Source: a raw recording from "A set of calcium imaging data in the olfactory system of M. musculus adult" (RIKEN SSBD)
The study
The authors use in vivo two-photon GCaMP imaging in adult mice at successive stages of the olfactory system (sensory neurons, their axon terminals in glomeruli, mitral/tufted cells), comparing activity during nasal airflow and during odors at several dilutions.

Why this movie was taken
It is one of many trials, not chosen for what it shows, and may be uneventful. A tracheotomized mouse under artificial sniffing (one cycle per 0.6 s, inferred) receives 'Hex' (hexanoic acid or hexanal, unsure which) at 1:100, inferred from the label, for 12 s. GCaMP3 (brighter when calcium rises) is in mitral/tufted cells, probably dendrites in glomeruli. Onset, about 55 s, is inferred from sampled trials of the series, so offset would be near 67 s; no stimulus or breathing trace exists. Both panels show the same 286 x 24 µm strip, 0.66 µm per pixel. Top: fluorescence, lightly smoothed. Bottom: dF/F against the 48-53 s mean, blurred 4 µm: black no change, red +30%, yellow +80%, white +150% or more, blue -25%, cyan -50%. The 292 frames, 0.096 s apart, each average 3 scans, from 48.0 to 75.9 s of an 81 s recording. Motion and bleaching are uncorrected; detector offset is not subtracted.

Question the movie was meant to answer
Does calcium signal in this strip change around the odor period, and if so where, when and in which direction?

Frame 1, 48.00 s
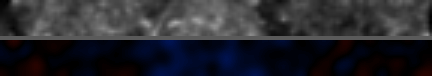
Mitral and tufted cells are the output neurons of the olfactory bulb, and here GCaMP3 reports calcium in what are probably their apical dendritic tufts. Each tuft normally fills one glomerulus, where axons of sensory neurons carrying the same odorant receptor release glutamate onto it. Local interneurons, including periglomerular and short-axon cells, inhibit both the axon terminals and the tufts, so an odor can raise a glomerulus's calcium or push it below rest. Because sensory neurons can also respond to airflow itself, artificial sniffing may already drive some of these tufts about every 0.6 s; the odor, expected near 55 s, will test what is added or suppressed.

The strip holds mottled, dendrite-filled territories, the central one brightest and crossed by short bright processes, probably thicker dendritic branches. A dark gap beside it probably marks a glomerular border, or a vessel or unlabelled cells. The tufts are in their pre-odor state: most areas sit close to the baseline mean, with weak patches either way, and the central territory lies slightly below it. That dip could be a low point in a sniff-linked or spontaneous calcium rhythm, but one frame cannot separate this from noise or slight tissue movement.

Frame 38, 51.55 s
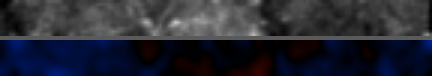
The tufts are already following the airflow before any odor: calcium rises and falls about once every 0.6 s, one artificial sniff. The rhythm is plainest in the territory farthest from the dark gap, which peaks near 48.8, 49.3, 49.9, 50.5 and 51.2 s at roughly 3-8% above baseline and falls about 5% below in between. The territory beyond the gap shows similar small waves, the largest reaching about 11% near 49.5 s before fading below baseline by 50.4 s. The central tufts are the least regular, ranging from about 5% below baseline to 12% above near 51.3 s.

In other mice, sensory neurons and mitral/tufted cells lock to the sniff without odor, partly because the sensory neurons respond to moving air (PMC7378796), so mechanical drive through the nose is the likely cause here. The size of the waves varies from sniff to sniff and between territories, as expected if each glomerulus receives its own receptor type with its own sensitivity to airflow. Small focus changes locked to airflow could add to them, but the unequal timing and the steady thick processes argue against movement as the whole cause.

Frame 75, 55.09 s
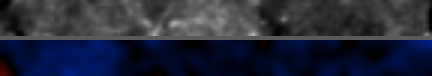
The tufts show no odor response yet, but keep their small airflow rhythm of about one cycle per 0.6 s. The farthest territory peaks near 53.0, 53.6 and 54.2 s at 6-8% above baseline and drops to about 5% below between sniffs. The territory beyond the gap reaches about 11% near 54.2 s, and the central tufts about 8% near 54.9 s. At 55.09 s, about the inferred onset, all territories sit 3-7% below baseline, which is the usual low phase of the sniff rather than inhibition.

Over the pre-odor sniffs the farthest tufts peak about 0.06 s before the other two territories. That lead is shorter than one frame and emerges only from averaging many sniffs, but it suggests that their receptor input answers the airflow earlier. A single rigid focus movement would not easily give different territories different phases. Odor must still reach the epithelium and drive sensory neurons, and GCaMP3 then lags the calcium.

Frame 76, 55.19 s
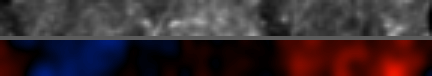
The tufts beyond the dark gap have abruptly gained calcium, faster than in any earlier sniff. Within about 0.1 s that territory goes from a few percent below its baseline mean to about 12% above it, and to about 30% in the hottest spot near its far end, where dendrites visibly brighten. The average level is still no higher than the largest airflow waves before it, but the step is twice as big as any of theirs. Such a fast, shared rise suggests a synchronous volley of sensory-axon glutamate, with calcium probably entering the tufts through NMDA receptors and voltage-gated channels as the mitral and tufted cells fire. The hot patch may be a more strongly driven branch or a second glomerulus.

The rise begins from the trough of the airflow rhythm, so it comes with an inhalation. The central territory only returns to about its mean and the farthest one stays low, so the drive is selective. With the central processes still in place, a uniform tissue shift is unlikely, though local focus change remains possible. The timing fits the inferred odor onset, but an unusually strong airflow burst would look the same in one frame; persistence or repetition with each sniff would favor odor.

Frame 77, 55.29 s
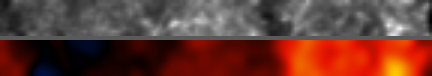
The tufts beyond the dark gap are still filling with calcium. In another 0.1 s most of that territory climbs from about 12% to roughly 30-50% above baseline, and the hot patch reaches about 70%. The hot patch gains most, followed by the dendrites near the gap, where strands now stand out, so strong drive spans the territory rather than one branch. Continuing glutamate release and tuft firing probably sustain the rise, perhaps helped by excitation shared among tufts of the same glomerulus. GCaMP3's lag means calcium itself may have risen earlier and more steeply.

The response falls off sharply at the gap, supporting a glomerular border there. The central territory gains only about 10%, which could be weak drive, scattered light from its neighbor or the ordinary airflow wave. The farthest territory has returned to baseline, as it does in each sniff, so its earlier dip was not lasting inhibition. At more than three times the largest airflow wave, the response is now more likely to be odor, but repetition across sniffs is still untested.

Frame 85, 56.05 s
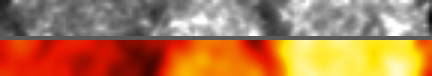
The tufts are answering in two pulses, about one sniff apart, so each artificial inhalation is probably delivering a fresh load of odor. Beyond the gap, calcium climbs to roughly 80-100% above baseline by 55.57 s, sags only slightly by 55.77 s, then reaches about 100-120% by 56.05 s. GCaMP3's slow decay, continued firing or both could bridge the pulses.

The central tufts peak near 30%, fall to about 15%, then rise to 40-50%. They relax while their neighbor stays bright, so scattered light cannot explain most of their signal; they probably receive their own weaker input. The farthest territory follows the same rhythm, reaching only about 20-30% on the second pulse, while the border before the central territory stays low. The larger second pulse could reflect odor building up in the nose or calcium summation.

This repetition strengthens the case for odor, though only two cycles are visible. The response is now graded across glomeruli rather than confined to one, with no inhibition evident.

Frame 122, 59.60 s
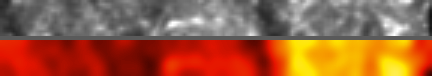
The tufts are being driven once per sniff while their response adapts. Beyond the gap, calcium peaks near 102, 98, 91, 86, 72 and 74% above baseline between 56.15 and 59.12 s, about 0.6 s apart, with troughs that sink from about 86% to 47%. The swing within each sniff does not shrink, so adaptation falls mainly on the sustained part of the response. Sensory axons probably still release a volley with every inhalation, while the drive left over between inhalations weakens.

The central tufts pulse too, their peaks falling from about 50% to 38% within one sniff and then staying near 30-37%, with troughs of 11-23%. The farthest territory swings between about 10% and 28%, with no decline yet in its peaks and no inhibition evident.

This uneven timing argues against bleaching as the main cause. Sensory-neuron adaptation, reduced glutamate release under presynaptic inhibition and periglomerular inhibition of the tufts could all contribute, as could falling odor concentration. After longer odor exposure, other work placed most of the habituation in the sensory neurons themselves (PMC4585128).

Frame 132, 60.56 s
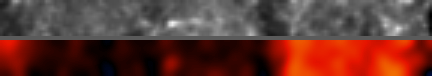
The tufts keep pulsing with each sniff and fall to a slightly lower trough every time. Beyond the gap, calcium peaks near 69% above baseline at 59.70 s, falls to about 37% at 59.98 s, recovers to about 59% at 60.27 s, then drops to about 33% at 60.56 s. The central tufts follow, from about 30% to 14%, back to 28%, then to 7%. Peaks and troughs each recur after about 0.58 s, so each inhalation probably still triggers glutamate release, with calcium being cleared between volleys.

The recovered peak means this low ending is mainly a trough. Because both peak and trough are about 5-10 points lower than a sniff earlier, slow adaptation continues underneath. The falls are no faster than the indicator allows, since GCaMP3 releases calcium with a half-time of about 0.13 s at body temperature (PMC4630588), so they can be real calcium decay; a focus shift could still contribute. The farthest territory pulses in step and nears 5% above baseline, except at its outer edge, still about 20% up, so inhibition remains unsupported.

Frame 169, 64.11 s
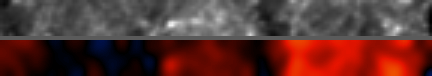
The tufts stop adapting quickly and settle into a nearly steady rhythm while odor is probably still flowing. Beyond the gap, peaks ease from about 57% above baseline near 60.9 s to 50% near 62.1 s, then hold at 45-48% for three sniffs. Troughs sink from about 35% to 23-26% and level off from 62.4 s. Each sniff therefore still adds about 20 points of calcium, probably from a fresh glutamate volley. The slow fall of the floor suggests weaker sensory input, sustained local inhibition or both, now balanced against that drive.

The central tufts swing between about 10-15% and 27-35% without clear decline, so adaptation is slower or already complete there. Dendrites near the gap and in the far patch stay highest beyond the gap, while the territory's middle lies a few points lower, a modest sign that tufts or branches differ.

The farthest territory rises to about 11-19% with each sniff and returns almost to baseline in the troughs. The patches that dip slightly below baseline appear only in that low phase, which argues against lasting inhibition.

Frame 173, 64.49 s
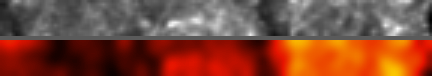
The tufts are being driven by another pulse late in the probable odor period. After barely changing until 64.20 s, calcium climbs together in all three territories over about 0.2 s, then slows by 64.49 s, as expected from a fresh inhalation-timed volley of glutamate. Beyond the gap it goes from about 26% to 48% above baseline, nearing 70% in the hottest part of the far patch. The central tufts rise from about 10% to 22%, and the farthest territory gains nearly 10%, so the earlier ranking of drive persists.

This peak matches those of the preceding sniffs, so drive and inhibition have probably reached a steady balance. The weakly dim patches in the farthest territory now sit at or above baseline, which argues against sustained inhibition. Local focus movement could add to so synchronous a rise, though the processes hold their positions.

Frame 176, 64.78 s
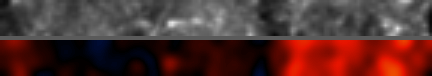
The tufts are falling into the trough after their latest pulse, as expected if sensory axons release less glutamate between inhalations while calcium is pumped out and GCaMP3 dims. Beyond the gap, calcium falls from about 48% above baseline to 24%, with the far patch still highest, up to about 43%. The central tufts drop from about 22% to 5%, mostly by 64.68 s. This low comes about 0.6 s after the last one, so it is a sniff-linked trough rather than odor offset, expected near 67 s. The strongly driven territory keeps its raised floor between pulses.

The central tufts show that GCaMP3 can lose three quarters of a signal in 0.3 s, so slow indicator decay alone does not hold up the floor beyond the gap. Faint patches in the farthest territory slip just below baseline again, suggesting a recurring trough rather than lasting inhibition. Even the gap dims, which could be defocused light from neighboring tufts or a small shared focus shift exaggerating the pulses, although the processes stay in place.

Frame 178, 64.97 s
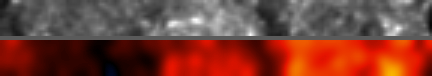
The tufts are being driven again, so the low at 64.78 s was a trough between pulses, not the end of the odor response. Calcium starts to rise about 0.6 s after the previous rise began, as expected if the next inhalation carries odor to the sensory neurons and their axons release another volley of glutamate. Over 0.2 s the territory beyond the gap climbs from about 24% above baseline to 38%, and the hottest part of its far patch to nearly 70%. The central tufts go from about 5% to 23%, passing 14% on the way.

Both gain a similar 14-18 points, yet only the territory beyond the gap keeps a high floor. Slow GCaMP3 decay alone does not easily explain that difference; sustained glutamate release or firing between inhalations probably adds to it.

The farthest territory gains only about 5%, and its dim patches nearly vanish, again weakening sustained inhibition. That unequal gain argues against focus shift as the sole cause, though it could contribute.

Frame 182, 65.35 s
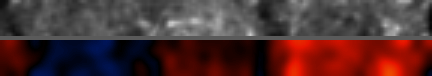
The tufts complete another pulse and fall into the next trough, about 0.6 s after the low at 64.78 s, so each inhalation probably still delivers odor. Calcium peaks near 65.07 s, then the central tufts relax first, slipping from about 24% above baseline to 18% by 65.16 s and to 7% by 65.35 s. Tufts beyond the gap hold near 41-42% until 65.16 s before dropping to about 22%, with the far patch up to about 43%. This lag of about one frame suggests that glutamate release or firing outlasts the volley a little in the strongly driven territory, and it is hard to explain by a shared focus shift alone, though the gap's dimming means one could deepen the trough.

Most of the farthest territory now dips slightly below baseline, on average about 3%, more broadly than at 64.78 s. Brief inhibition between inhalations is possible, but sniff troughs before odor were as low or lower, so odor-evoked inhibition remains unsupported.

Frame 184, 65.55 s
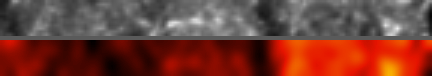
The tufts are being driven by another pulse, starting about 0.6 s after the previous rise began, so odor probably still arrives with each inhalation. The territories do not rise quite in step. Central tufts go from about 7% above baseline to 11% at 65.45 s and 15% at 65.55 s, a steady climb. Tufts beyond the gap barely change at first, then jump from about 24% to 36% by 65.55 s, with the hottest part of the far patch near 67%. Because the central tufts also relaxed first in the last pulse, their receptor input or local inhibition may run slightly earlier, though the difference is at most about one frame.

The farthest territory also begins to rise by 65.45 s and swings from about 3% below baseline to 10% above, a larger gain than in the last pulses. So quick a reversal shows that its dip was neither bleaching nor lasting inhibition. A shared focus shift could add to the rise, but does not easily explain the stagger.

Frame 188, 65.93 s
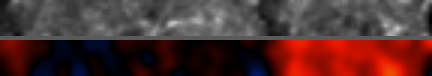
The tufts complete another pulse and return to a trough about 0.6 s after the last one, so odor probably still arrives with each inhalation. Beyond the gap, calcium tops out near 45% above baseline, with the hottest part of the far patch around 75%, and nearly holds from 65.64 to 65.74 s before falling to about 24%. This peak lies between the two before it and the trough is no lower, so the response has probably settled into a steady balance of sensory drive and inhibition rather than adapting further.

The central tufts level off at only about 12-16% between 65.55 and 65.74 s, less than in the last two pulses, then sink to about 2%. They do not clearly relax before their neighbor this time, so any difference in timing is small and varies between sniffs, whereas their weaker peak hints that the central drive is still fading.

The farthest territory drops from about 12% above baseline to near baseline, with small patches just below, as in earlier troughs. The border beside the gap also dips slightly below baseline, so a focus shift could be deepening these lows, and inhibition remains unsupported.

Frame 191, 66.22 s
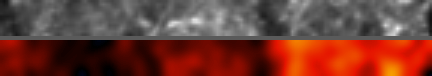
The tufts are being driven by another pulse, beginning about 0.6 s after the last rise, so odor probably still arrives with each inhalation shortly before its expected end near 67 s. The territories again rise slightly out of step. Central tufts begin to gain calcium by 66.02 s, reach about 14% above baseline by 66.12 s, then nearly level off. Tufts beyond the gap hardly change at 66.02 s, then climb from about 25% to 33% by 66.12 s and 36% by 66.22 s, with the hottest part of the far patch near 63%, and are still rising.

A central lead of at most about one frame appears in this rise, as in the rise near 65.4 s. It keeps open the idea that their receptor input or local inhibition is timed slightly earlier, or that their smaller response simply levels off sooner.

The farthest territory moves from baseline to about 6% above, its peak also coming near 66.22 s. This is no larger than its airflow waves before odor, so odor may now add little there. Different sizes and timings among the territories argue against focus shift alone.

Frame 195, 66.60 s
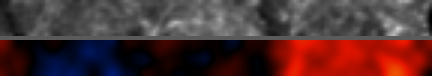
The tufts finish another pulse and sink into a trough about 0.6 s after the last, so this is probably still the sniff rhythm rather than odor offset; a missing rise over the next sniff would be better evidence of offset. Central tufts begin losing calcium first, slipping from about 15% above baseline at 66.22 s to 6% by 66.41 s. Meanwhile tufts beyond the gap peak near 40% at 66.31 s and still hold 38% at 66.41 s, with the hottest part of the far patch near 70%, and then fall to about 25%. The lag of about 0.1 s is one of the clearest so far. The central receptor input probably ends sooner, or local inhibition cuts it off faster, but not every pulse shows such a lag.

The central tufts then reach baseline, with specks just below it, and much of the farthest territory dips slightly below, about 3% on average, as in sniff troughs before odor. All territories and the border fall together between 66.41 and 66.50 s as the central processes dim, so a focus shift may deepen this low; inhibition remains unproven.

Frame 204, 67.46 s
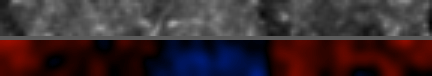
The tufts have probably lost their odor drive: after one more pulse, the rise due about 0.6 s later fails to appear in the responding territories, close to the inferred offset at 67 s. Beyond the gap, calcium climbs to about 36-38% above baseline by 66.79-66.89 s, with the hottest part of the far patch above 70%. It then falls to about 16% by 67.18 s, hesitates there for two frames, and drops to 8% by 67.46 s, when the next pulse should be near its peak. The high floor between pulses is therefore dissolving, as expected if glutamate release stops and tufts clear their calcium, with GCaMP3 decay adding a tail. The hesitation may be a last weak volley from lingering odor or from air alone.

Central tufts rise to about 12%, then drop to 6% below baseline and stay there. This could be inhibition outlasting the odor, but sniff troughs before it were about as low. Meanwhile the farthest territory peaks near 66.8 and again near 67.4 s, each time about 5-6% above baseline, so it keeps the sniff rhythm without the odor-sized response. It is probably still following airflow; its opposite change argues against uniform bleaching or a shared focus shift.

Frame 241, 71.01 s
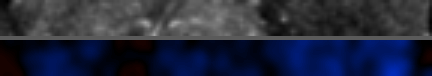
The tufts have stayed without odor drive, and the most strongly excited ones have swung below their resting level. Beyond the gap, calcium falls from about 8% above baseline through zero near 67.65 s to 7% below by 68.04 s and 10% below by 68.4 s, and remains there, with the far patch lowest, near 12-16% below. The airflow rhythm has not stopped: the farthest tufts still rise and fall every 0.6 s, peaking near 67.9, 68.5, 69.2, 69.8 and 70.4 s, around a level that slips to about 3% below baseline. The central tufts waver irregularly between baseline and 10% below.

Beyond the gap only a faint trace of that rhythm remains, clearly smaller than before the odor. The loss of both resting calcium and sniff-linked swing suggests that these tufts now receive less airflow drive, probably because their sensory neurons adapted to the odor or because their axon terminals are still inhibited; periglomerular inhibition of the tufts could also contribute. Uniform bleaching cannot explain the sudden, uneven drop or the weakened rhythm, but bleaching or focus drift could add to the deficit.

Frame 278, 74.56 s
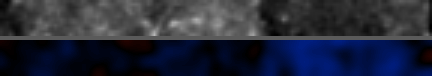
The tufts that odor drove hardest remain below their resting level, about 7 s after the probable offset. Beyond the gap, calcium stays roughly 8-12% below baseline throughout, with no rebound or clear recovery and hardly any sniff-linked swing. The far patch is usually lowest, near 11-17% below, and comes close to its surroundings only around 74.5 s, too briefly to count as recovery.

The farthest territory still follows the airflow, rising about every 0.6 s from 8-9% below baseline to between baseline and 4% below. The central tufts swing less regularly, between about 12% below near 72.0 s and baseline near 72.7 s. Tufts beyond the gap follow that joint high at 72.7 s only faintly. Their deficit is therefore mainly local rather than uniform bleaching or drift, though all territories lie a few percent low, so slight shared bleaching is likely.

Slowly recovering sensory neurons or prolonged glomerular inhibition could reduce both resting firing and the airflow response. Because calcium-bound GCaMP3 absorbs more light, the most active tufts may also have bleached more, but that alone should not flatten a rhythm measured as a fraction of brightness. Recovery would favor physiology, but none is visible yet.

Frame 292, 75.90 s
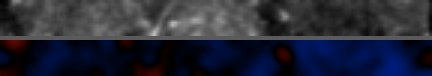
The tufts remain without odor drive at the end of the movie, and those beyond the gap are still mostly 5-12% below rest, about 9 s after the probable offset, with no clear recovery. No pulse like those during odor appears in any territory. The farthest tufts nevertheless keep a weak airflow rhythm, from about 9% below baseline to 1-3% below with peaks near 75.1 and 75.8 s, so the artificial sniffing clearly continues and it is the odor drive that has gone.

The central tufts edge just above baseline at 75.04 s and slip to 9% below by 75.6 s, without a clear single-sniff rhythm in this stretch, while the central diagonal process changes appearance at 75.04 s, so focus may contribute.

Overall, odor probably drove graded, sniff-locked excitation on top of an existing airflow rhythm. It adapted mainly by losing its sustained part, and was strongest beyond the gap. The deficit left there, together with the weakened airflow rhythm, fits adapted sensory input or lingering presynaptic inhibition better than bleaching alone, though without visible recovery the movie cannot decide between them.

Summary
Mitral and tufted cells receive odor input through dendritic tufts in glomeruli, where sensory axons release glutamate and local interneurons regulate both sides of the synapse. Before odor, calcium already waxed and waned about every 0.6 s, usually by less than 10%, most clearly in the farthest territory, probably because sensory neurons respond to airflow itself, as known in other mice (PMC7378796). From 55.19 s, tufts beyond the dark gap filled rapidly, reaching about 100% above baseline by 56.15 s. Central tufts gained about 50% and the farthest territory 25-30%, suggesting glomeruli with graded sensitivity to this odor.

The response pulsed with every sniff throughout the odor period, probably because each artificial inhalation delivered odor and evoked a glutamate volley. It adapted until about 62.5 s and then changed little beyond the gap: late peaks there were about 40-48% and troughs 22-26%, while the last central pulses shrank to 12-16% and fell nearly to rest between sniffs. After a last pulse near 66.9 s, the next failed to appear by 67.46 s. From about 68 s, the strongly driven tufts sat roughly 10% below rest, without clear recovery by 75.90 s, while the farthest tufts kept following the airflow.

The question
Yes: calcium rises around the inferred odor period, and the movie shows this clearly. The increase starts at 55.19 s, is strongest beyond the gap, intermediate centrally and weakest in the farthest territory (56.05 s). It persists as pulses (64.78 and 66.22 s show a trough and a rise) and collapses by 67.46 s. The later decrease, strongest beyond the gap, is visible through 75.90 s, but its cause is not settled. Small dips elsewhere during odor match the troughs of the pre-odor airflow rhythm, so inhibition during odor is not established. Three other trials of the same label show the same onset, ranking, pulsing and later deficit, so the response is repeatable. Attribution to odor still rests on inferred timing: there is no blank trial or breathing trace.

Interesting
1. Odor changed the timing of the farthest tufts. Their peak came about 0.1 s later in the sniff during odor than with air alone, and returned close to its earlier phase afterward, in this trial and the three others. Odor may therefore recode a glomerulus by phase as well as by size. Central tufts led those beyond the gap by only about 0.02-0.04 s on average during odor. Confidence is moderate for the first, low for the second. Faster imaging aligned to recorded airflow, with a structural reference dye, could test both.

2. Adaptation removed the raised floor far more than the pulses: beyond the gap, troughs fell from about 86% to 24% while each sniff still added roughly 20 points. Sustained glutamate release or firing may fade while each volley survives. GCaMP3's half-time of about 0.13 s at body temperature (PMC4630588) is too short to create the floor alone. The difference is clear, the cause uncertain; glutamate-sensor imaging across odor dilutions could test it.

3. The post-odor deficit was deepest where excitation had been strongest, and the airflow rhythm there shrank to about a third of its pre-odor size, against about two thirds in the farthest territory. That favors reduced airflow drive, through adapted sensory neurons or lingering presynaptic inhibition; other work found mainly peripheral habituation that recovers over minutes (PMC4585128). The resting brightness beyond the gap is similar at the start of all four trials, so if they were recorded in numerical order the deficit recovers between them, which argues against permanent bleaching. I am fairly sure of the deficit and weakened rhythm, less sure of their origin. Longer recordings, varied laser power and imaging of sensory-axon terminals would help.

